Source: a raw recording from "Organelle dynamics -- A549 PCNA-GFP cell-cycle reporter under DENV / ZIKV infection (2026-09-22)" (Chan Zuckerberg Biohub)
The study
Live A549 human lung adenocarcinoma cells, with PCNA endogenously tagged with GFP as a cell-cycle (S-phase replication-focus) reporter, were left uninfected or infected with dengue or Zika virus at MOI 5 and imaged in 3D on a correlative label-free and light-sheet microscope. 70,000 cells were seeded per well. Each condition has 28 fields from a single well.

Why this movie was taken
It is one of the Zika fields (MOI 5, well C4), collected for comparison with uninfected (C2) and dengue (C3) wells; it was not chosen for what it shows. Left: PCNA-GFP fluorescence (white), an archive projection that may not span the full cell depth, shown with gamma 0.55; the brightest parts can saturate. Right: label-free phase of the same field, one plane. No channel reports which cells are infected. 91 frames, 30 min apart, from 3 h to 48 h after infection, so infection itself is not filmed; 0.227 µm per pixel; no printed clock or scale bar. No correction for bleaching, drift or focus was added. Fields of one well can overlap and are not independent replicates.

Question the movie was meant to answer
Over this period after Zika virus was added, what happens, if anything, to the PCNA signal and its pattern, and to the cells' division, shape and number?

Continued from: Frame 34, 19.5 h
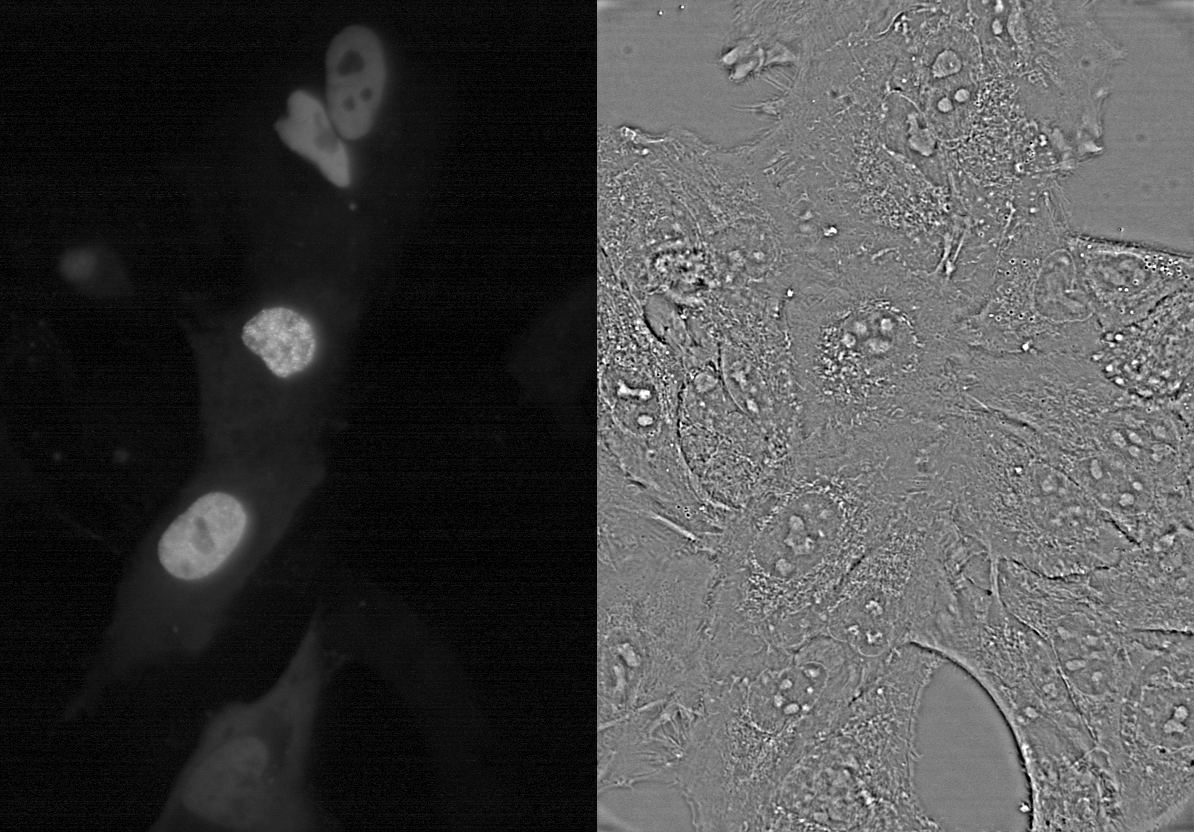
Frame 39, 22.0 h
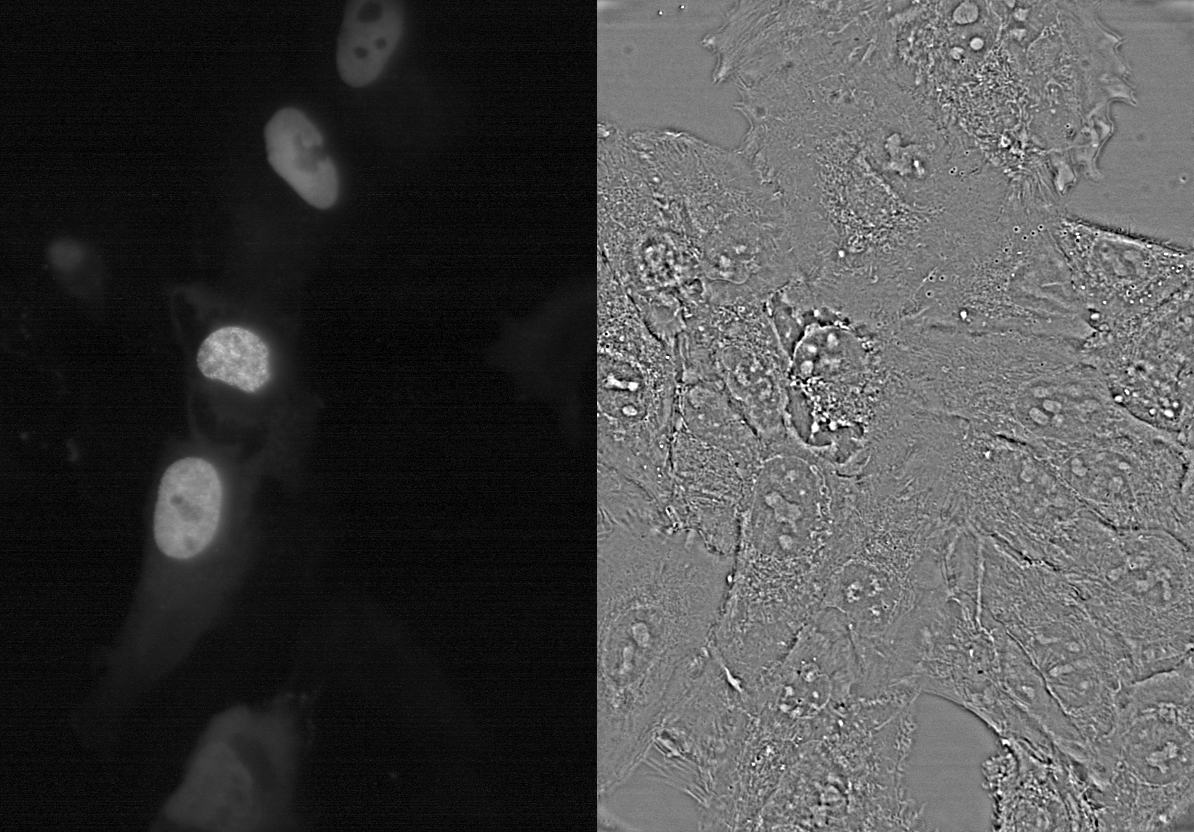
The upper sister is now retracting, and its cytoplasm opens into large PCNA-free holes. They appear from 20.5 h and by 22.0 h lie around the nucleus, whose lower face is flattened, while phase shows a granular cell body drawn in with a sharp, refractile border and smooth, clear areas outside it. Gaps torn in a thinning lamella would look like this; so would swollen vacuoles. In other human cells Zika swells ER-derived membranes into vacuoles that can end in paraptosis-like death (PMC6971992), but nothing here identifies ER, and swollen endosomes or uninfected stress could look similar. The nucleus stays intact with patchy PCNA foci 10 h after they appeared, within the 13–17.5 h that S phase lasts in the uninfected well, so replication is not yet delayed.

The lower sister keeps a bright, faintly mottled nucleus without dividing, so G2 entry remains uncertain. The upper pair's nuclei separate and the indented one regains a smooth oval outline, which favours transient pressure over fixed viral indentation. Beside the lower gap, a granular cell with a bubbled edge protrudes by 22.0 h. No death is visible yet.

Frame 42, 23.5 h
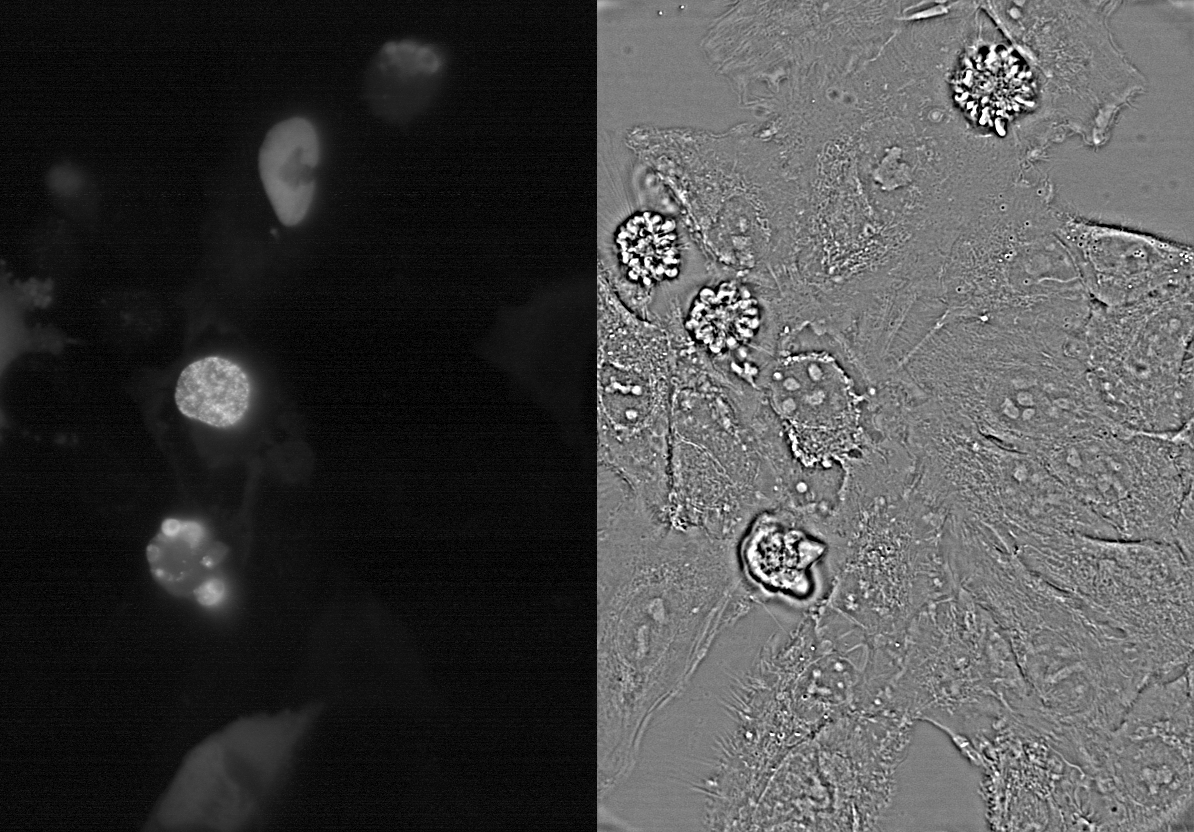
Apoptosis-like death now breaks out, taking four cells in 1.5 h. The lower sister goes first: by 22.5 h its nucleus has broken into several PCNA-bright globes inside a contracted, blebbing cell. Abrupt karyorrhexis with no preceding metaphase figure suggests caspase-driven apoptosis rather than mitosis. By 23.0 h three more cells bleb at once: two adjoining PCNA-dim cells, which are compact rosettes by 23.5 h, and the upper member of the upper pair, whose PCNA clumps and then spreads through the shrunken body. A549 cells are reported to undergo apoptosis by 48 h at high Zika dose, though wild-type A549 cells survived low doses (PMC7349056), so these deaths are early but fit; bystander signals or imaging stress remain possible.

The upper sister survives: its cell body stays drawn in, its nucleus rounds up again, and PCNA foci persist 11.5 h after they appeared, still a normal length of S phase. The sister without obvious cytoplasmic holes is the one that died, so the holes are a poor sign of damage. The surviving upper-pair cell stays diffuse, while most PCNA-dim cells remain spread.

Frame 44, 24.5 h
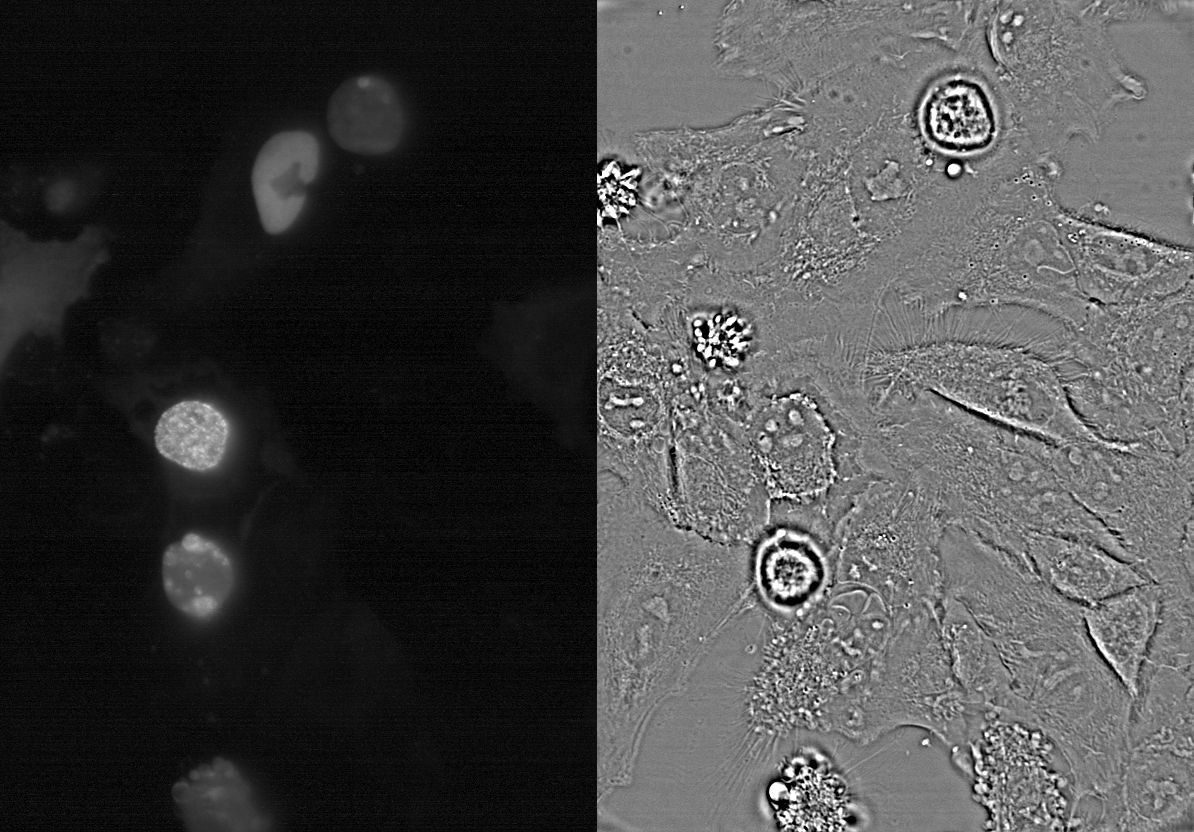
Death and division now run side by side in this well. The lower-edge cell, born in the mitosis near 15 h, is the fifth to die. Spread at 23.5 h, it contracts behind coarse blebs by 24.0 h and is a compact remnant by 24.5 h. The earlier dead lower sister and upper-pair cell stop blebbing and become smooth, refractile spheres. They still hold PCNA, so their membranes have probably not fully ruptured. A granular cell beside the lower gap draws in behind a bubbled margin, perhaps heading the same way.

Meanwhile a PCNA-dim cell toward the right rounds smoothly at 24.0 h and is replaced by two angular, spreading cells, almost certainly daughters, so mitosis remains fast. At the left edge, a cell with whole-cell PCNA goes from blebbing to spreading, perhaps after division.

The upper sister keeps its foci, 12.5 h after they appeared. The upper nucleus has an apparent notch where an irregular, PCNA-poor nucleolus meets its edge; unlike the true indentation of its outline at 18–20 h, this is PCNA exclusion rather than pressure.

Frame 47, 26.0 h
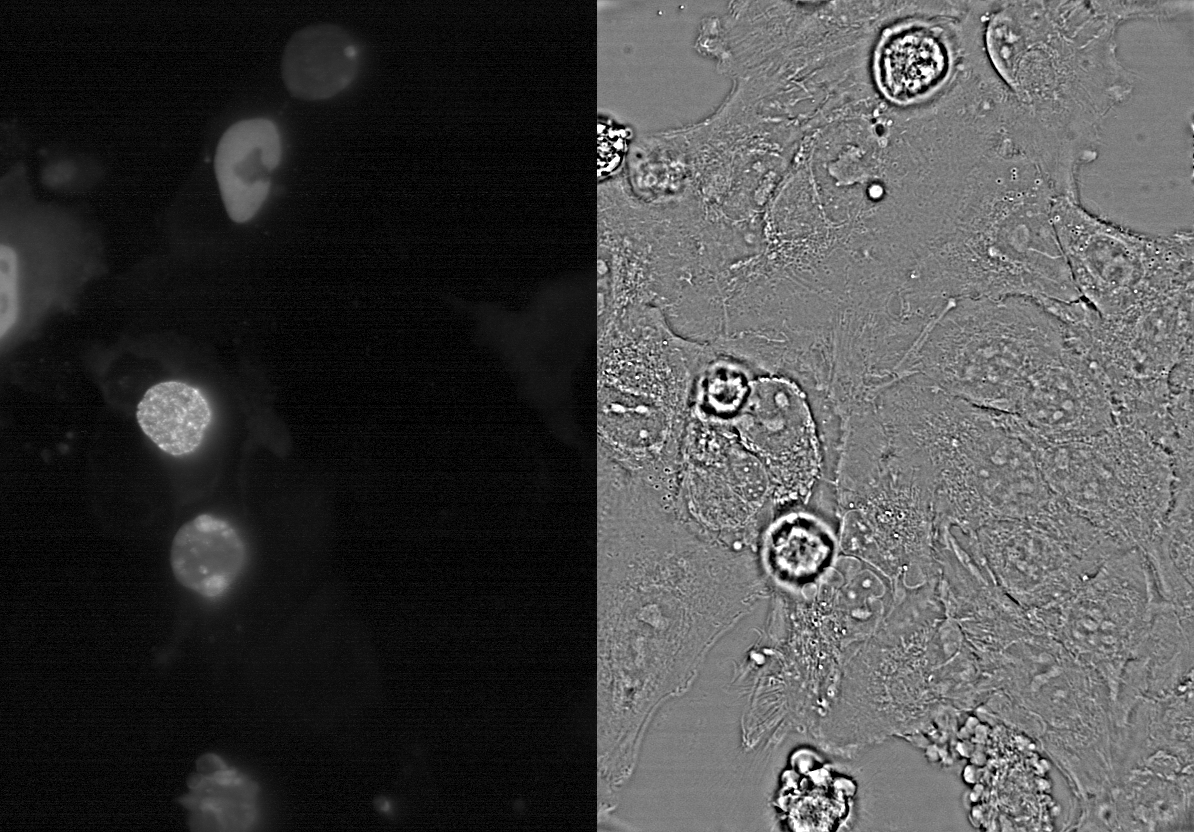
Mitosis continues beside the dead cells. The spindle-shaped, PCNA-dim cell at the field's centre-right, drawn in on retraction fibres at 24.5 h, is two round daughters by 25.0 h. They have flattened by 25.5 h, and paired nuclei with nucleoli lie there at 26.0 h, so mitotic exit is still fast. The previous pair of angular daughters also spreads flat. At the left edge, a nucleus with PCNA-free nucleoli comes into view from 25.5 h inside PCNA-rich cytoplasm, which fits G1 import after the suspected division.

The upper sister still holds dense PCNA foci, now for 14 h. That is within the 13–17.5 h of uninfected cells, but those have usually begun to gather large late-S clusters by this point and this nucleus has not, so its replication may be running late. PCNA-poor spaces still change beside its nucleus.

The corpses retain PCNA without recovering. The granular cell beside the lower gap keeps a heavily blebbed margin but remains attached, so its death is not established. The surviving upper cell stays diffuse. No other cell clearly starts dying.

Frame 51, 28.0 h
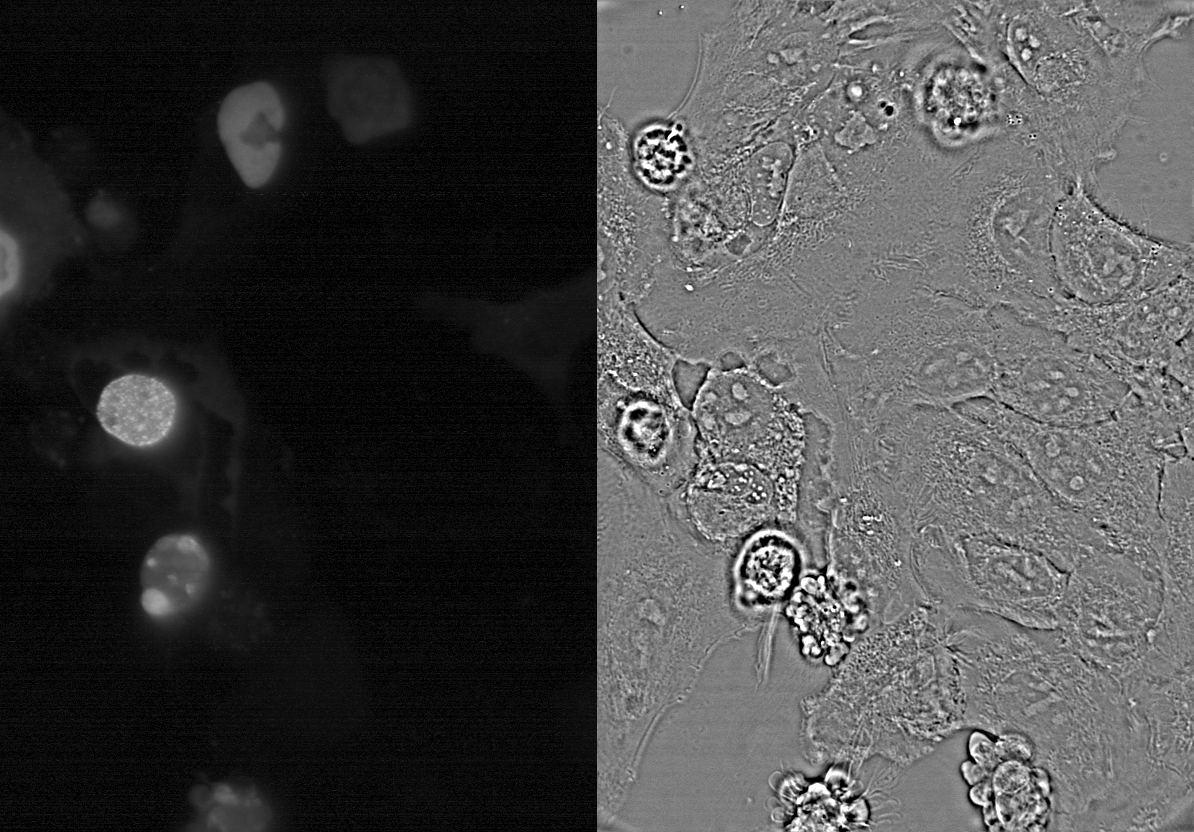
Cell death resumes here, while the surviving sister stays in S phase. A PCNA-dim cell beside the dead lower sister is flat at 27.5 h and a blebbing rosette by 28.0 h, so collapse is again abrupt. The granular cell by the lower gap contracts behind coarse blebs but stays attached, so whether it is dying remains open. Along the upper border, the dead cell loses its PCNA clump by 27.5 h, then its sharp refractile outline by 28.0 h as it dims and broadens. This suggests secondary necrosis with a leaking membrane, though focus may contribute.

The surviving sister's coarse PCNA network becomes finer points and a peripheral rim, the pattern uninfected nuclei show in mid-to-late S before clusters form. Reaching it only about 14–16 h after foci appeared suggests slow progress rather than a full stall. Some PCNA-free spaces around it match smooth, sharp-edged areas in phase, consistent with gaps between thin cytoplasmic sheets.

The surviving upper cell stays diffuse, and no new division is clear.

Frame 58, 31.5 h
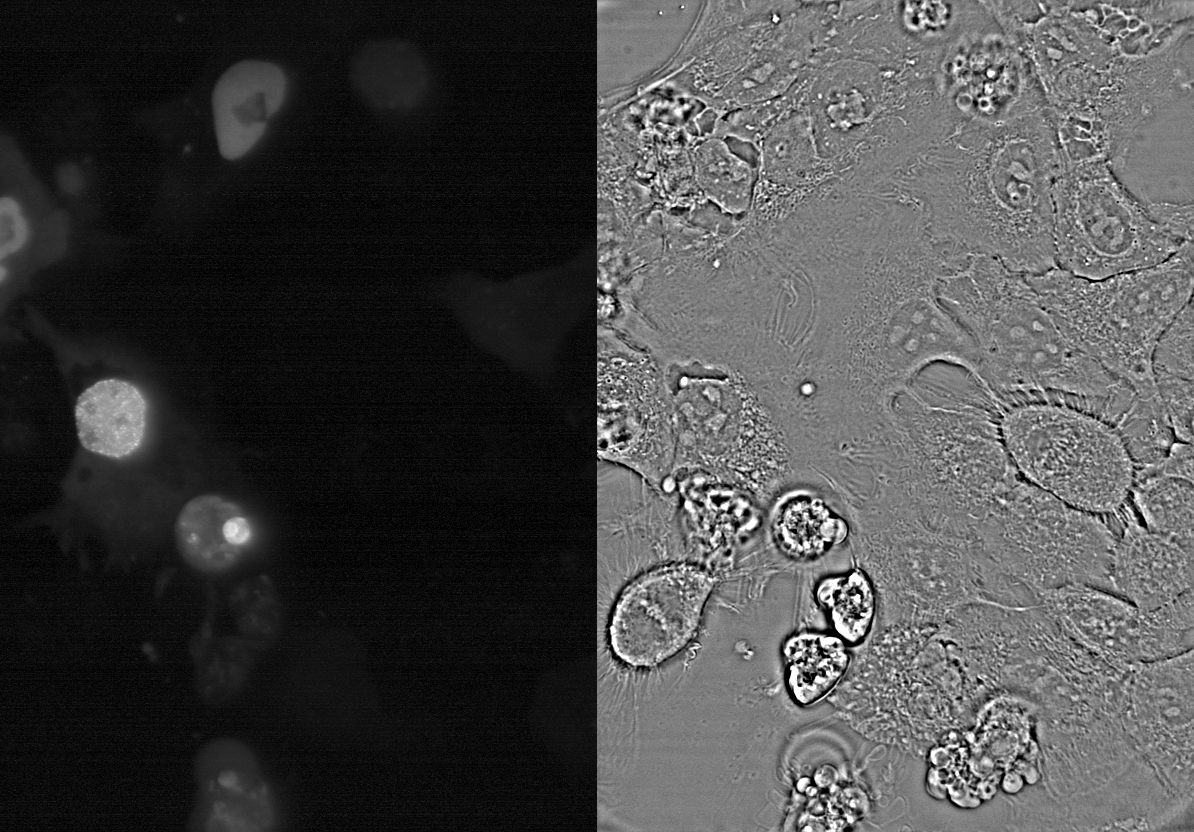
Death and mitosis continue side by side, and the surviving sister outlasts another neighbour. The granular, PCNA-dim cell just below it blebs at 30.5 h and is a compact remnant by 31.5 h. By 29.0 h a second shrunken body lies beside the earlier rosette, either a new death or part of that cell; both then become angular and condensed. The refractile upper-left corpse breaks down into granules by 31.5 h, suggesting lysis or uptake by neighbours.

Several PCNA-dim cells enter mitosis. One at centre-right rounds on retraction fibres at 30.0–30.5 h and is flat at 31.0 h with a fresh border across its site, so it probably divided; another is a sphere at the right edge at 31.0 h and gone by 31.5 h; a third, beside the first, is rounded on fibres at 31.5 h. The flat cell at the left gap also rounds between 31.0 and 31.5 h, with a central bar resembling a metaphase plate.

The survivor's PCNA changes from 30.5 h: diffuse signal rises, the nucleoli stand out as holes again, and only fine points, many along the nuclear rim, remain by 31.5 h. That is 19.5 h after foci appeared, beyond the 13–17.5 h of uninfected cells, and without their large late-S clusters, so S phase is now prolonged and clamps are probably coming off without a normal finish. Its cytoplasm still withdraws on one side and spreads toward the dying neighbour. Infection of any individual cell remains unknown.

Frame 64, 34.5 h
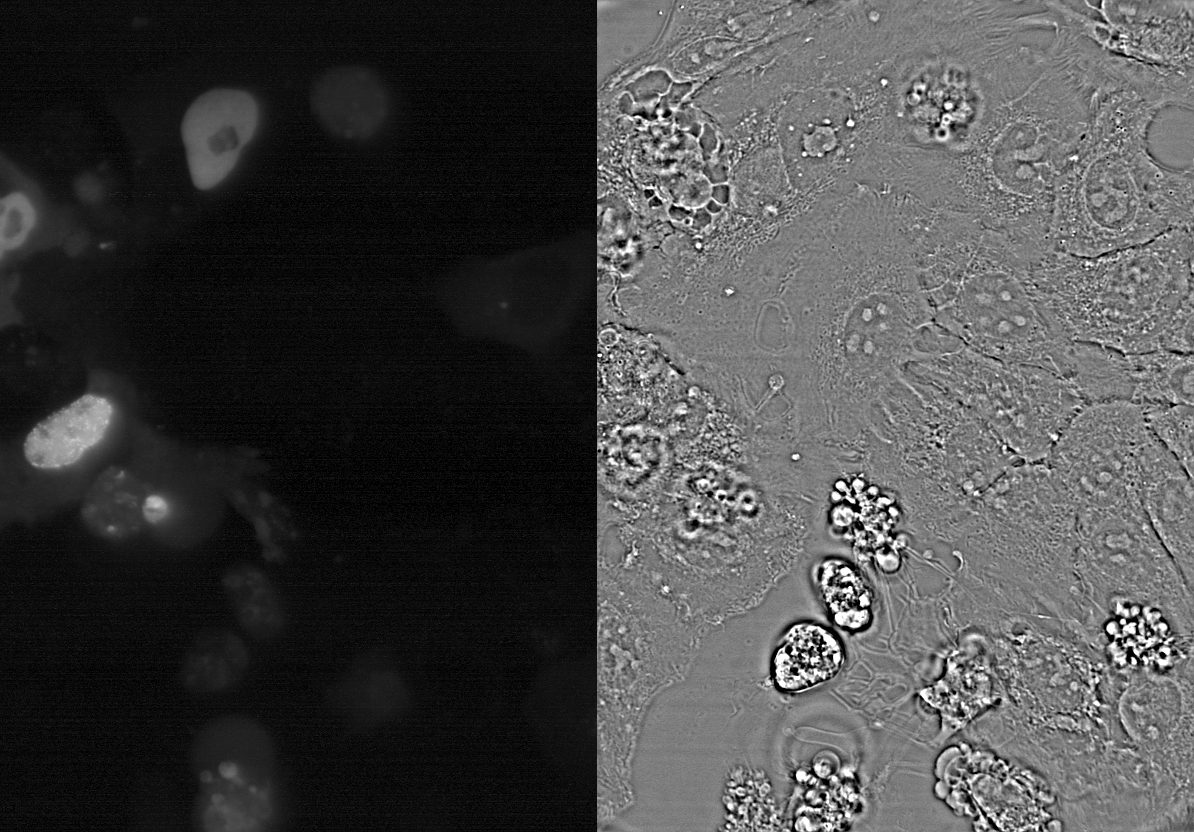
Both suspected mitoses finish, then another wave of death follows. The cell with the metaphase plate is replaced by angular, respreading daughters by 32.0 h, and the rounded cell on the right has flattened, probably after dividing too. From 33.5 h a granular cell at lower right contracts behind blebs, and by 34.0 h two other spread, PCNA-dim cells have become rosettes. The coarsely blebbing cell below them partly flattens at 32.0–32.5 h, its nucleus still visible, before blebbing again, so blebbing alone does not mark the point of no return.

The dead sister loses its refractile edge at 33.5 h and its PCNA drops by nearly half, leaving a pale, speckled body with one bright globe. Its remains and a neighbouring corpse now lie within or beneath the spreading sheet around the survivor, suggesting engulfment, though lysis under overlapping cells could look similar. The survivor's nucleus elongates and is now mostly diffuse, with sparse fine PCNA points, chiefly at its rim, 22.5 h after foci appeared. Some clamps may linger on unfinished or stalled forks, but active replication is no longer evident.

At upper left, large clear vacuoles ring a granular cell by 34.5 h. Viral membrane swelling is possible, but so is corpse uptake.

